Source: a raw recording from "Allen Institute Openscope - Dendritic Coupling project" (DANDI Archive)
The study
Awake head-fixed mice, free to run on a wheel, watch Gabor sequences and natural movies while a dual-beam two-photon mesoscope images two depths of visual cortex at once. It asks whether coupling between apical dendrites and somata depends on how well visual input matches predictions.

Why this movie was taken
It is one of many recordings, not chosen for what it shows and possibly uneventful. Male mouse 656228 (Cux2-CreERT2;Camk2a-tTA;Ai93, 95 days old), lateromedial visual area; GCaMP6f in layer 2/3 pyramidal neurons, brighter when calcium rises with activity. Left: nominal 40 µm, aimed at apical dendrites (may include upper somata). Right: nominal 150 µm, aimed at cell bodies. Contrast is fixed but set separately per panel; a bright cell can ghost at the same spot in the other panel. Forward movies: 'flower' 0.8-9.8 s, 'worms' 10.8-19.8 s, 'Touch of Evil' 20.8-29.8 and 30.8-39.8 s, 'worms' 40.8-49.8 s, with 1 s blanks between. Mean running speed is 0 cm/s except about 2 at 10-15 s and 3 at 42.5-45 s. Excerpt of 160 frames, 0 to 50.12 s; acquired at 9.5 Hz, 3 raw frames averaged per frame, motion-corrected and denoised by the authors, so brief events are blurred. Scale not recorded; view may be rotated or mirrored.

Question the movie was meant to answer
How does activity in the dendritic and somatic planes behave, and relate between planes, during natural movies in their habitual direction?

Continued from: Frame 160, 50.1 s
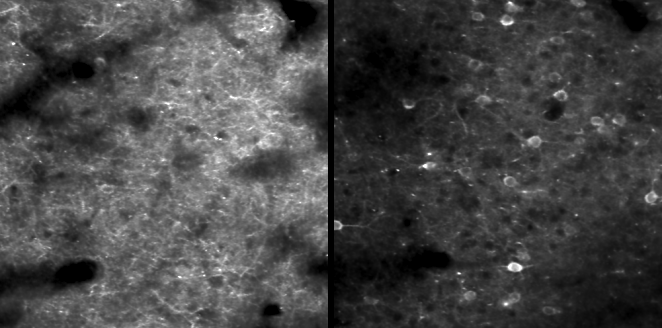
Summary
Layer 2/3 pyramidal neurons show sparse, brief calcium rises. Spikes open calcium channels in the soma and probably back-propagate into dendrites, while tufts can also generate local signals; GCaMP6f reports both, though in this genotype most single spikes are missed in wide-field images (PMC8060029). In the deep plane, one neuron lit with its proximal dendrites at 4.1-4.4 s. Another burst in two rounds at 9.5 and 10.7 s and again at 29.3 and 30.6 s, clearing over about 2 s. A soma at the edge of the view fired around 20.2 and 39-40 s, and a small structure, probably part of a soma, at 11.7, 13.6, 23.3 and 43.5 s. In the shallow plane, processes flashed alone or in groups, notably at 6.0, 8.5, 12.0, 17.7, 24.0, 28.7 and 42.9 s. An upper soma fired at 42.9 s, and a long process loaded at 47.9 and 48.9 s. The background also rose broadly at both depths (3.5, 10-14, 29-31, 33.7, 42.9 and 49 s) and was lowest near 15.4 s, around the end of reported running.

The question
The movie answers this partly. Both depths show sparse events on a shared background that rises and falls together, although leakage between planes may exaggerate the match. Deep somata and their adjacent dendrites rose together at 4.4, 9.5, 10.7, 29.3 and 30.6 s. No tuft was traced to its soma, shallow spots over the strongest deep soma were probably crosstalk, and many shallow processes lit without a visible deep partner, so neither coupling nor uncoupling is shown.

Some activity repeats. A sequence at both depths around the end of 'flower' (8.5-10.7 s) recurred about 20 s later, near the end of the first 'Touch of Evil', with the same shallow group preceding the same deep burst. One shallow process flashed 6.6 s into both 'Touch of Evil' showings, but also at a similar point in the first 'worms'. The repeats therefore follow position in the 10 s cycle better than film identity. They were incomplete: the strong burst was absent at the other movie ends. With no mismatched stimulus here, dependence on prediction cannot be tested.

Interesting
First, the recurring sequence. I am confident that the same places were active in a similar order, but not of the cause: clip endings, anticipation of a change, an internal network sequence and chance are all open. Another recording of this field two days later had several of the same deep cells active at similar points within movies with other titles, which favours timing. Many more repeats, with shuffled clip durations, would separate these.

Second, proximal dendrites dimmed before their soma after strong bursts (largely faded by 11.3 s, against a ring at 12.6 s). The directly viewed soma saturates the display, but its dimmer crosstalk image does not, and that fell to half only at about 11.7 s, so the order is probably real. Faster extrusion from thin processes could explain it; decay fits on raw data would test this.

Third, the broad rises at both depths. Four peaked 2.1 to 2.9 s into a movie (3.5, 13.6, 33.7 and 42.9 s) and two of those came without running, so summed visual or state-driven activity is plausible. Brief interictal-like events are a known risk in some GCaMP6 lines and were seen in 1 of 7 mice of this genotype (PMC5604087); these rises were uneven and modest, so I think that less likely. Local field potential, pupil and axial-motion records would distinguish them.

